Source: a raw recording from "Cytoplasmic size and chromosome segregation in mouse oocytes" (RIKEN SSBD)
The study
The authors artificially halve or double the cytoplasm of mouse oocytes, film controls alongside, and ask whether cytoplasmic size affects the spindle, which has no centrosomes, and chromosome segregation in meiosis I.

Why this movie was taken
It is one of many recordings made to compare oocytes of different cytoplasmic size. Whether this one is halved, doubled or control was not recorded, nor was the stage at the first frame. Left panel: confocal fluorescence, a maximum projection of 11 planes 4 µm apart, so depth is lost and material outside the stack is not seen. No markers are named: green (EGFP channel) is probably spindle microtubules and magenta (mCherry channel) probably chromosomes, both inferred. Right panel: transmitted light, middle plane only. There are 199 frames, about 5.03 min apart, from 0 to 995 min; 22 are missing and black. The field is 53 µm, 0.119 µm per pixel. Jumps of the whole field are probably the microscope re-centring on the chromosomes. Images are smoothed (gamma 0.8), with one fixed contrast per channel, so a weak channel can show mostly background; bleaching is uncorrected.

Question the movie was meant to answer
How do the spindle and chromosomes behave over time in an oocyte of a given cytoplasmic size?

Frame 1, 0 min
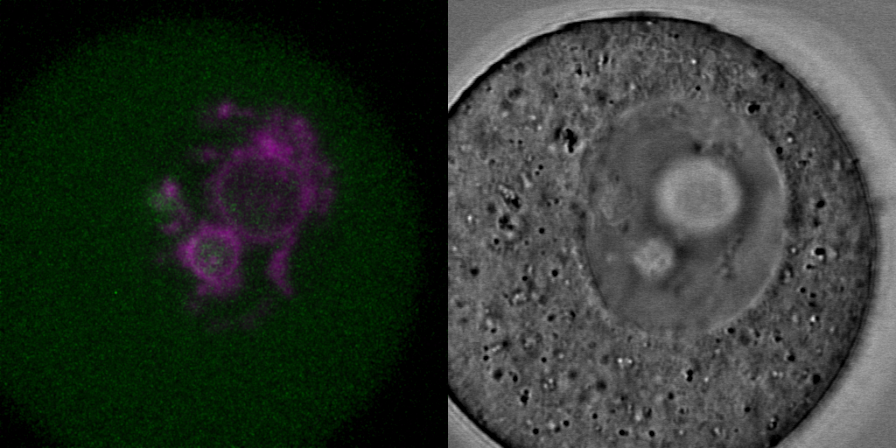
This is a fully grown mouse oocyte, which stores its duplicated chromosomes in a large nucleus, the germinal vesicle, while arrested in prophase of meiosis I. On resuming meiosis, the nuclear envelope breaks down and the paired homologues condense. Lacking centriole-containing centrosomes, the oocyte then builds its spindle from many acentriolar microtubule-organising centres and from microtubules nucleated around chromatin. The spindle becomes bipolar, aligns the bivalents and moves to the cortex, where one set of homologues is discarded in a small polar body. The experiment asks whether the volume of cytoplasm, which supplies the spindle's components and dilutes nuclear factors, changes this process.

Here the oocyte is still arrested, or has not yet visibly left arrest: the nuclear boundary is smooth and intact, and two prominent nucleoli remain. The probable chromosome marker shows uncondensed chromatin wrapped around both, with strands and clumps beyond, but no separate bivalents. Chromatin ringing the nucleoli is typical of oocytes competent to mature. The probable microtubule marker is diffuse, with no spindle; its faint nucleolar signal is probably nonspecific. The oocyte spans roughly 57 µm, against 70–80 µm normally, so it may be a halved one, though a single plane cannot prove that.

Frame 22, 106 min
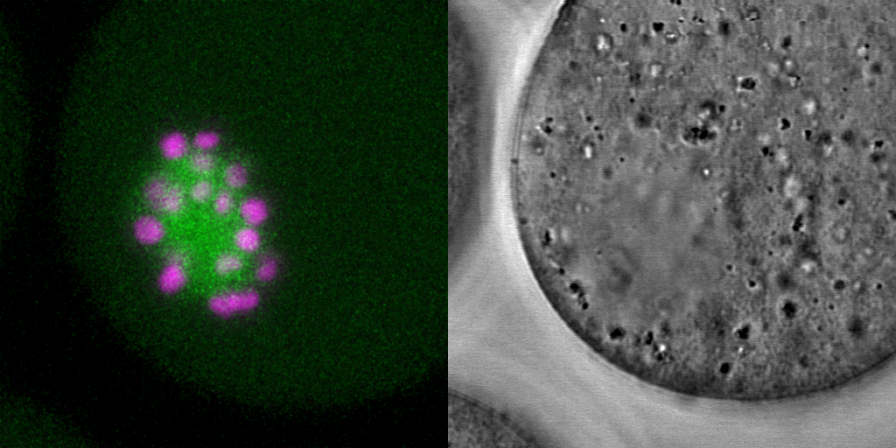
The oocyte has entered prometaphase I and is assembling a spindle. By 5 min the nucleoli have gone and the nuclear boundary is fading, by 10 min it has gone, and the chromatin condenses into bright clumps. The oocyte was therefore already committed to maturing at 0 min, with Cdk1 activity presumably rising.

The chromatin stays clumped to about 50 min while the probable microtubule signal builds around it, a place where RanGTP favours nucleation. Between 50 and 70 min the clumps separate into discrete bodies, presumably bivalents.

From 75 min tracking moves to an adjacent oocyte: both cells are in view at 75–80 min, and by 91 min the second is centred and the first is leaving. This oocyte is slightly larger in projection, about 57 against 54 µm, and at a similar stage: its bivalents already surround a microtubule mass at 75 min, and by 90–106 min they form a group about 17 × 21 µm around a denser one. In other mouse oocytes, expanding microtubules and motors push chromosomes to the surface of such a ball before bipolarity; that probably explains this arrangement. No clear poles or metaphase plate exist yet. The nearness to the cortex belongs to this second cell.

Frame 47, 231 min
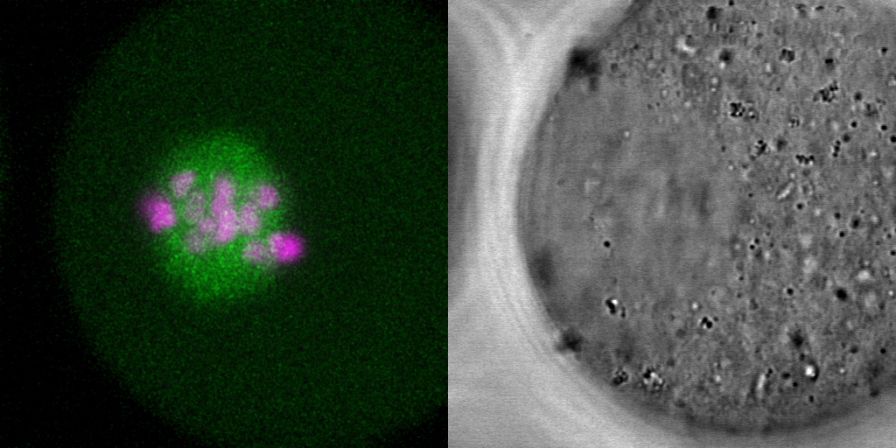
The spindle becomes bipolar during this interval, and the chromosomes start to congress. Until about 146 min the probable bivalents still sit mostly around the microtubule mass. By 171 min the probable microtubule signal extends past them at two opposite ends, and by 231 min it forms a blunt barrel about 20 × 15 µm, with chromosomes in a broad central belt. In other mouse oocytes, kinesin-5 and sorting of microtubule-organising centres drive this elongation, while chromosome-arm motors and kinetochore attachments bring bivalents to the equator. The drawn-out chromosome at 191 min may be under pull, though overlap could mimic this.

The belt is still about 11 µm deep, with clumps at its flanks, so this is late prometaphase I and alignment is incomplete.

The spindle now lies roughly parallel to the nearby cortex but is no nearer to it, so migration is not evident. Granules have left the cytoplasm between them, perhaps excluded by the spindle or by cortical actin reorganised under chromatin signals.

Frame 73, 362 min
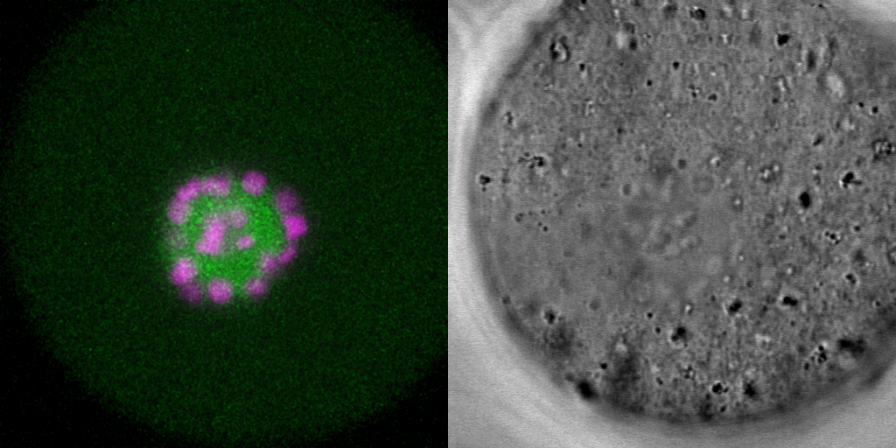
The spindle probably turns until its long axis points toward the viewer, so the chromosome belt is now seen from a pole. At 251 min the probable microtubules still extend past the belt on both sides; the belt looks tilted at 276 min and becomes a rim of chromosomes by 296 min, then persists to 362 min. The rim is about 16–17 µm wide, with a few chromosomes inside, as in prometaphase and metaphase I belts of other mouse oocytes. Collapse back to a chromosome-coated ball is less likely, because chromosomes would then cover more of the face.

Anaphase is not evident, but neither alignment along the axis nor spindle length can be judged here.

In projection, the spindle centre moves from roughly 18 to 25 µm from the formerly nearest cortex, and granules partly refill the clear zone there. That favours exclusion linked to the spindle, though a focal change could contribute. Cytoplasmic actin forces may reposition it; migration toward cortex above or below remains possible.

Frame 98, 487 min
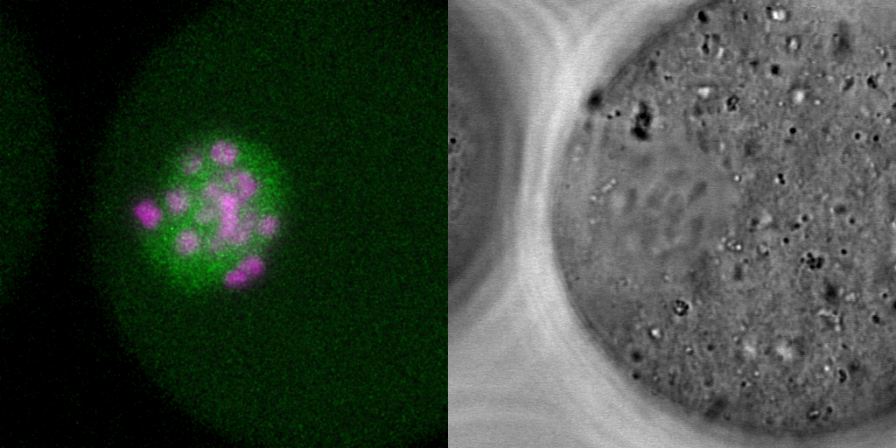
The spindle is now clearly off-centre and approaching the cortex, the step that lets one homologue set enter a small polar body. Its centre moves from about 24 to 14 µm from the nearest cortex, about half of this by 402 min, averaging roughly 0.08 µm/min. The oocyte's projected outline stays about 57 µm wide throughout, so a focal change is an unlikely explanation, though rolling could contribute. In other mouse oocytes, formin-2- and Spire-dependent cytoplasmic actin, and later Arp2/3-driven flow, move the spindle. A granule-poor zone again links spindle and cortex, supporting exclusion by the spindle or its actin.

The axis still wobbles: the chromosomes appear pole-on at 467 min, but at 447 and 487 min microtubules extend past them on opposite sides, suggesting tilt. From 402 min more chromosomes lie inside the rim. By 478 min most chromosomes form a band seen nearly from the side, but one lies alone roughly 10 µm from it, at the pole facing the cortex, and is still there at 487 min. It has probably not yet become bioriented. A small group also remains at the spindle's margin. No homologue sets have separated, so anaphase has not visibly begun.

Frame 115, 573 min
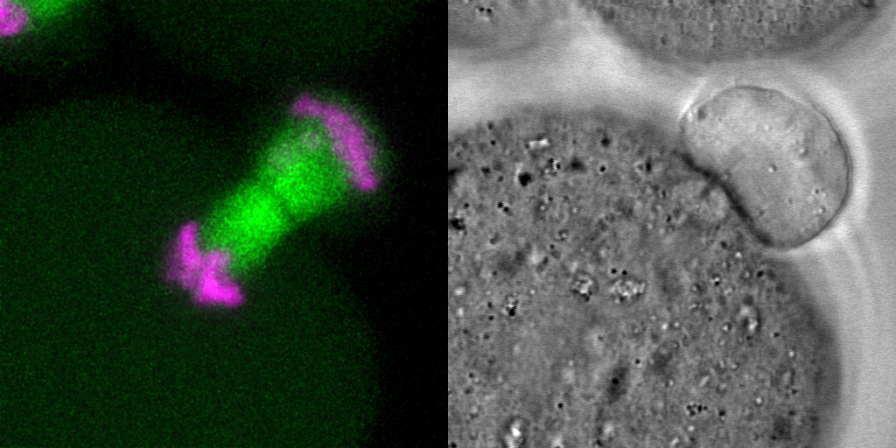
The oocyte goes from metaphase to telophase I within about 20 min, with delayed chromatin, and cytokinesis begins pinching off the polar body. No other spindle enters the field before anaphase, so this is still the same cell. One chromosome sits near a pole until 523 min; by 533 min it is no longer separate, so it probably congressed, though tilt could hide it. The plate is still single and uneven at 553 min, and by 563 min two sets lie roughly 9 µm apart, so anaphase begins between these frames. They are about 18 µm apart at 568 min, when the polar body already bulges, and 22 µm at 573 min, the outer set against its cortex. At 568 min a chromatin body lies alone midway between the sets; at 573 min two bodies trail the outer set. Lagging chromosomes, perhaps wrongly attached, would explain them.

In projection the spindle centre goes from about 24 µm from the cortex at 533 min to 18 µm at 553 and 12 µm at 563 min. Depth and rolling of the oocyte hide how close it already was. In other mouse oocytes, falling Cdk1 activity drives a further 8–9 µm of actin-dependent spindle movement after anaphase onset, which makes the cortex protrude (PMC6168559). Antiparallel central-spindle microtubules bridge the sets; their dark midline coincides with the furrow, where dense midzone proteins probably exclude the marker. The polar body is nearly granule-free, consistent with spindle and actin excluding organelles.

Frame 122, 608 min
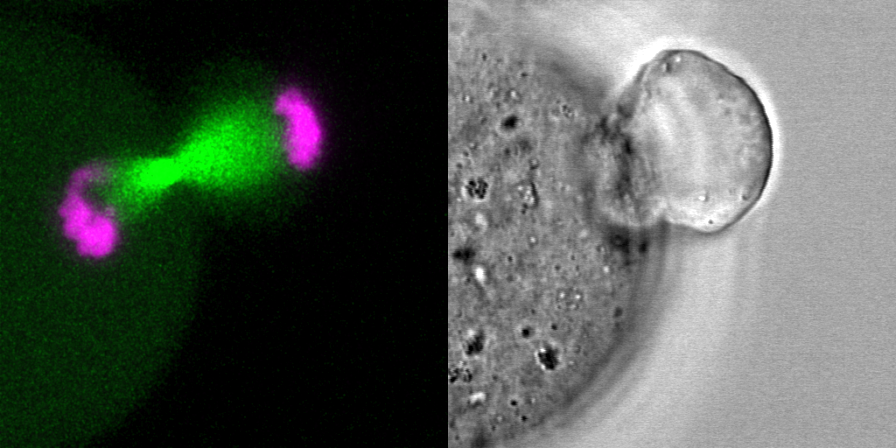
Cytokinesis is advancing towards abscission: the contractile ring has squeezed the central spindle to a narrow bridge between oocyte and polar body. Most change is complete by 583 min. The chromosome sets separate from about 22 to 26 µm, then only to about 27 µm, while the microtubule waist narrows from roughly 6 to 4 µm and then about 3 µm. This fits anaphase B sliding followed by actomyosin compaction of antiparallel bundles into a midbody-like structure; their crowding probably makes the waist brightest. The bridge persists, so abscission is not evident.

Microtubules fan more broadly on the polar-body side, where the enclosing cell looks rounder, though focus varies. Both chromosome sets remain compact, without visible nuclei, consistent with oocytes entering meiosis II without interphase.

The trailing chromatin catches up with the outer set: two bodies are still distinct at 583 min, one lies against the set at 588 min, and none is separate by 603 min. They were therefore probably lagging chromosomes delivered to the polar body; whether that was their correct destination cannot be seen. The neighbouring oocyte leaves the field by 603 min, but the bridge and polar body continue smoothly, so the cell followed is the same.

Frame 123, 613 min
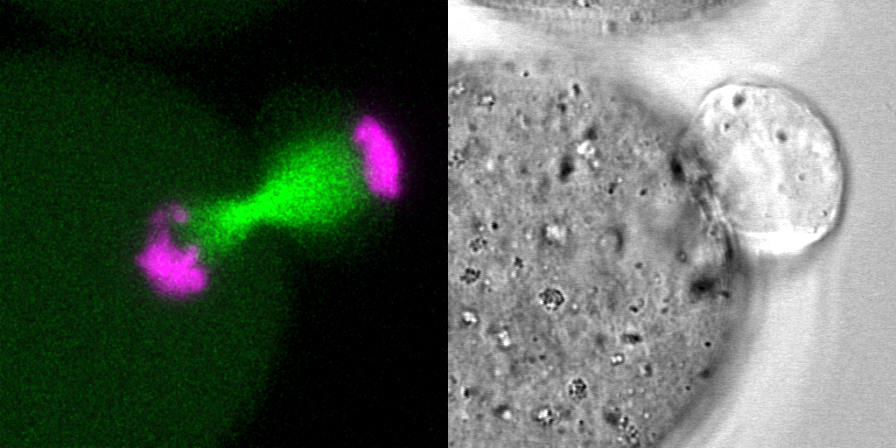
The oocyte holds in late telophase I, with the bridge to the polar body still intact and abscission not evident. The chromosome sets remain about 27 µm apart and the waist about 3 µm wide, so anaphase B elongation and furrow constriction have probably largely finished.

The probable microtubule signal is dimmer at the waist and toward the oocyte, possibly as the central spindle starts to disassemble; a slight tilt or depth change could also do this. The polar body looks rounder, about 17 × 20 µm, perhaps as cortical tension evens out, though its focus may differ.

The outer chromosomes form a compact plate. The oocyte's set keeps a thinner hook, already present at 608 min and now ending in a small rounded body, probably one or a few peripheral chromosomes. It lies beside the set, not in the midzone, so it does not indicate a lagging chromosome.

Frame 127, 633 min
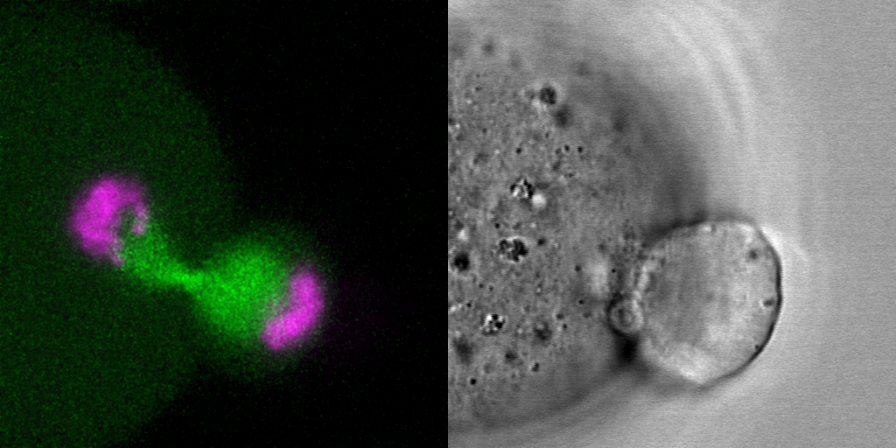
The oocyte is still in late telophase I, but the central spindle is compacting further into what is probably a midbody. The probable microtubule waist narrows from about 3 to 2 µm and, at 623–628 min, concentrates into a short bright knot between the two cells. Squeezing by the ring and antiparallel bundling would explain this. By 633 min the knot is dimmer but the bridge remains continuous, so abscission is not evident.

The oocyte's chromosomes open into a horseshoe around microtubules on the side facing the bridge. The hook I described as a few peripheral chromosomes is therefore probably part of a ring seen obliquely. The outer plate becomes a crescent, without a visible nucleus.

The sets' projected separation falls from about 27 to 24 µm. The division axis also swings about 50° with the polar body attached, probably because the whole oocyte rolls, so tilt may explain both the shortening and some of the shape changes; spindle recoil is possible.

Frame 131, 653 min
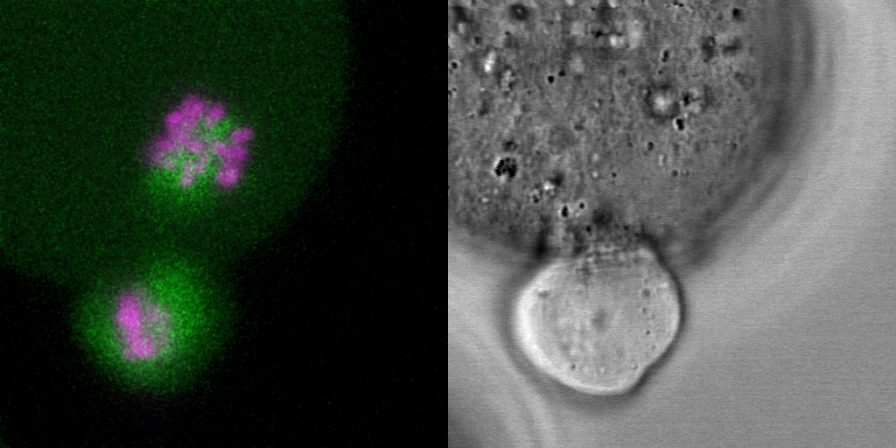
The oocyte is leaving meiosis I and probably starting to build its meiosis II spindle. The bridge microtubules thin to a faint taper by 643 min and cannot be followed between the cells from 648 min, consistent with the central spindle disassembling. Abscission cannot be confirmed, because the membrane bridge is unresolved and tilt may hide a thin remnant.

The oocyte's chromosomes loosen from a compact horseshoe into separate bodies, presumably dyads, across about 12 µm. Weak microtubule signal now lies among and beside them instead of forming a cone toward the bridge. In other mouse oocytes, cyclin B resynthesis restores Cdk1 activity and chromatin-driven microtubule assembly without an interphase; no nucleus or bipolar spindle is visible here.

The polar body's microtubule cone becomes a diffuse glow, probably disorganised microtubules or free tubulin, and its chromosomes stay clumped. They appear to leave its outer cortex, but the division axis swings a further 80° or so, so rolling and tilt could explain this.

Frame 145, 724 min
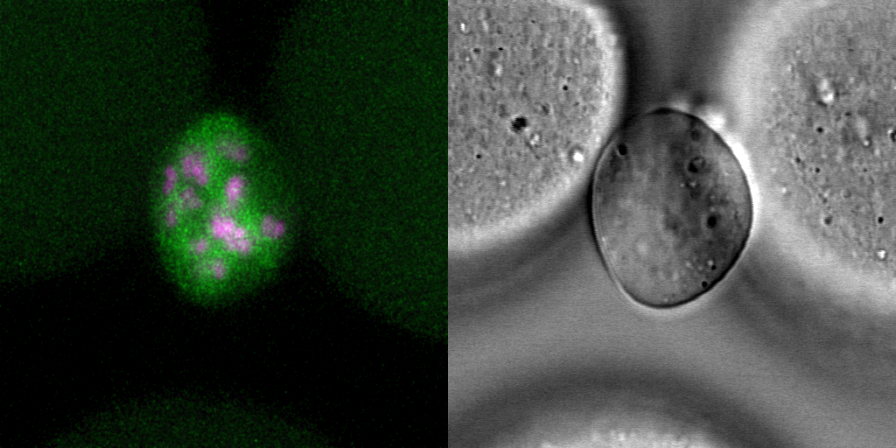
The oocyte and its polar body now take different paths, both without visible nuclei. The oocyte assembles a meiosis II microtubule mass: by 678 min the signal among its dyads brightens into a compact body about 16 × 11 µm, with chromosomes still scattered over it rather than aligned. It looks rounder at 688 min, so bipolarity is uncertain.

The polar body's clump loosens from 663 min into separate bodies, spread across about 15 × 17 µm by 724 min. Bright, diffuse probable tubulin signal fills the cell with no organised spindle. It probably inherited an M-phase-like state but cannot focus poles or hold its chromosomes together; early degeneration is also possible. Its oval shape probably reflects squeezing between oocytes.

After 688 min the oocyte's spindle moves away from the polar body and leaves the field by 724 min. Independent rolling would favour, but not prove, completed abscission. Tracking now follows the polar body, so later frames may not report the oocyte's spindle.

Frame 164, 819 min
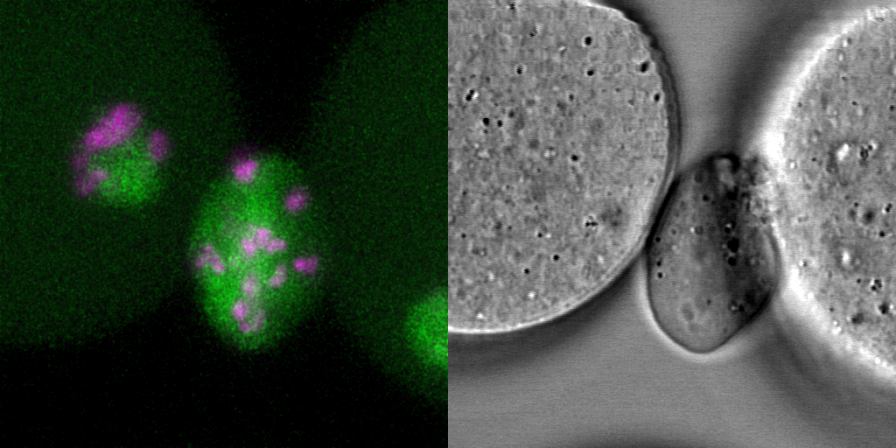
The polar body remains in an M-phase-like state but still does not assemble a working spindle. About a dozen separate chromosome bodies persist across roughly 12 × 18 µm, in bright, diffuse probable tubulin without poles, and no nucleus re-forms. From about 774 min, three compact bodies settle near its cortex while the rest stay inside; some now look two-lobed, as dyads would. Microtubules may push unattached chromosomes outward without sorting them, though projection hides depth. The cell lengthens from about 21 to 24 µm by 810 min, probably under pressure from its neighbours. Its ragged margin at 819 min could be early degeneration or a focal shift.

At 819 min one flanking oocyte shows chromosomes arched around one side of a microtubule mass, about 12 µm from its mid-plane edge. Faint chromatin there at 789–804 min and the sharper oocyte outline suggest this spindle entered the imaged depth rather than newly formed. This is a neighbour, not the polar body's sister: the sister spindle left the field inside the oocyte on the other side, which is about 56 µm wide, whereas this one is about 49 µm. The sister oocyte also shows a microtubule mass, only partly in view, probably its own meiosis II spindle.

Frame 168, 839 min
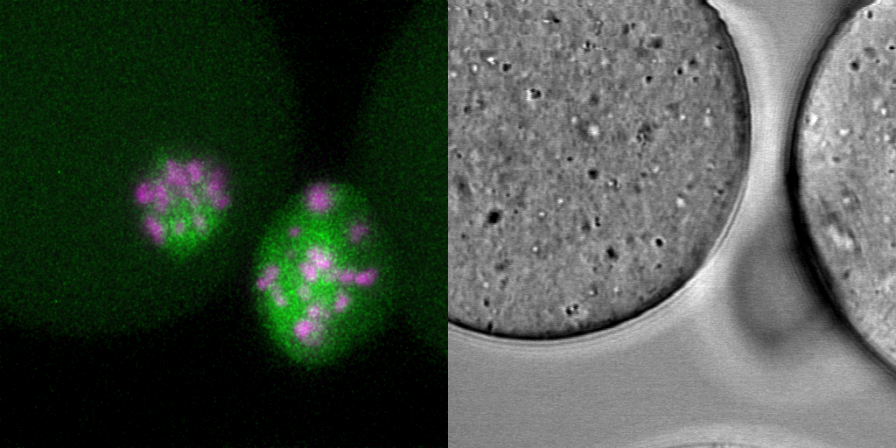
The flanking oocyte's probable meiosis II figure now shows about a dozen separate bodies, presumably dyads, across the face of a compact microtubule mass about 11 µm wide. At 824 min they still arched around one side; by 829 min they overlie most of it. This could be a chromosome-coated prometaphase ball or a plate turned toward the viewer, so alignment cannot be judged. Spindle rotation, chromosome spreading, or more of the spindle entering the imaged depth could explain the change. The imaging plane did move: by 839 min the polar body is blurred in transmitted light although its fluorescence remains sharp.

The polar body barely changes. Its chromosomes stay dispersed in bright tubulin without poles or a nucleus. The granular material beside it persists through 829 min, so it was not just a momentary focus effect. That material carries little tubulin signal, and the polar body's fluorescent outline stays smooth, so it may be shed fragments rather than general breakdown.

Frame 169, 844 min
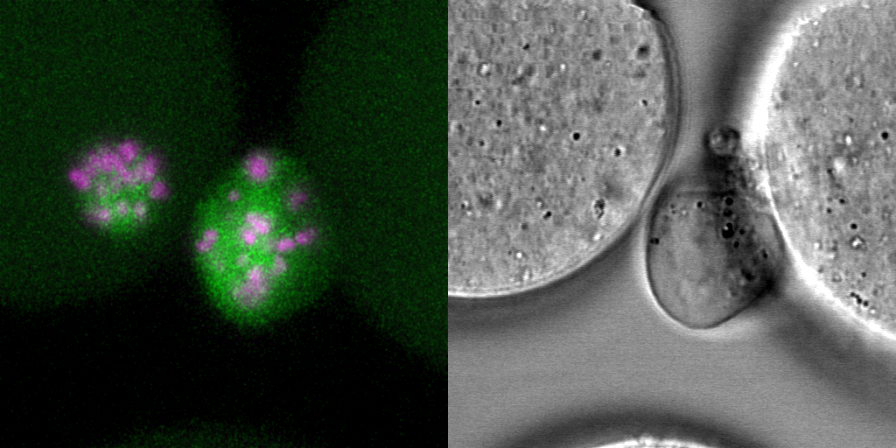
Both cells hold their states over these 5 min. The polar body still has scattered chromosomes in bright probable tubulin, without poles or a nucleus. Its individual bodies keep nearly the same arrangement, so there is no sign of active sorting; only the deepest cluster, farthest from the isolated cortical chromosome, looks more diffuse, perhaps from tilt or overlap.

With the polar body back in focus, its free membrane is smooth and intact, which argues against general lysis. Granules and dark droplets now appear to overlie or lie within the side pressed against the other oocyte, where tubulin signal is dimmer. My suggestion of shed fragments is therefore less certain: these could be organelles segregated from the tubulin-rich cytoplasm, or early local degeneration. A separate round body about 3–4 µm wide, lacking visible chromatin, is still probably a fragment.

The flanking oocyte's dyads keep their ring-like spread over the microtubules, with no new alignment or anaphase evident.

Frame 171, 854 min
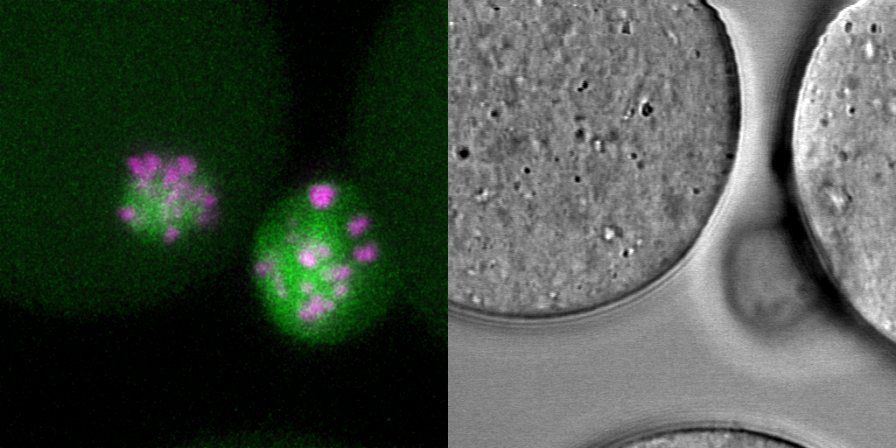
The flanking oocyte's probable meiosis II spindle is still changing how its dyads are arranged or presented, with no stable metaphase plate evident. At 844–849 min the dyads overlie most of the microtubule mass. By 854 min most arch around one side again, leaving microtubules more exposed toward the other, much as at 819–824 min. A wobbling spindle that carries its chromosomes as a group would explain this return, though dyads moving over an unaligned prometaphase figure is possible. No separating chromatid sets are visible.

The polar body remains M-phase-like, with no poles or nucleus. Its three cortical bodies keep nearly the same spacing, and the two beside the isolated one look brighter, probably because the imaged depth shifted. The deepest cluster, diffuse at 844 min, is sharp again, so that blur was not chromosome decompaction.

The imaging plane moves off the polar body, so the granules cannot be traced; its fluorescent outline stays smooth, with no sign of lysis.

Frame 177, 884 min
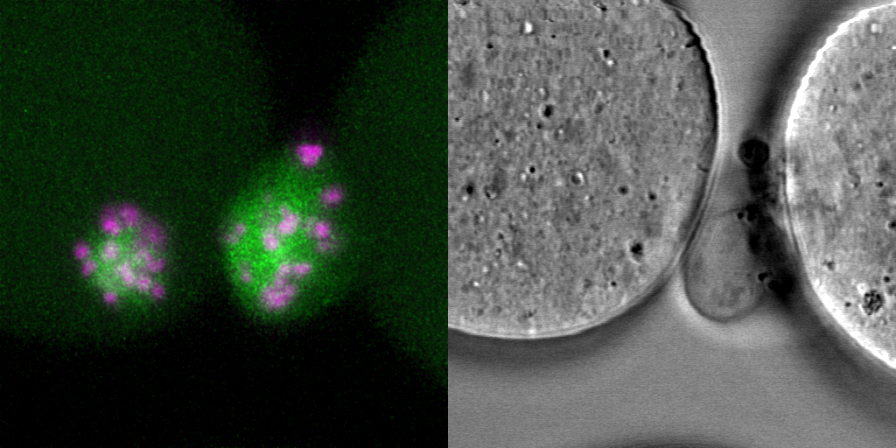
The three chromatin bodies I placed at the polar body's cortex may instead lie in material beside or outside it. Between 864 and 884 min the polar body becomes wedged between the oocytes and tapers, and the isolated chromatin body comes to project past its tubulin-rich outline. That body coincides with a dark, round structure about 3 µm wide, so my earlier description of the round body as lacking chromatin now looks doubtful. The other two overlap the dark granular strip against the neighbouring oocyte. Fragmentation or local degeneration could have shed chromosomes, but debris autofluorescence or overlap in depth could mimic this. The remaining chromosomes stay scattered, with no poles or nucleus, and the visible membrane remains smooth.

The flanking oocyte's dyads again spread over the microtubule mass without anaphase or a clear plate. The figure shifts about 5 µm relative to the oocyte outline but stays roughly 9–10 µm from the nearest visible cortex, which favours the whole oocyte rolling over spindle migration.

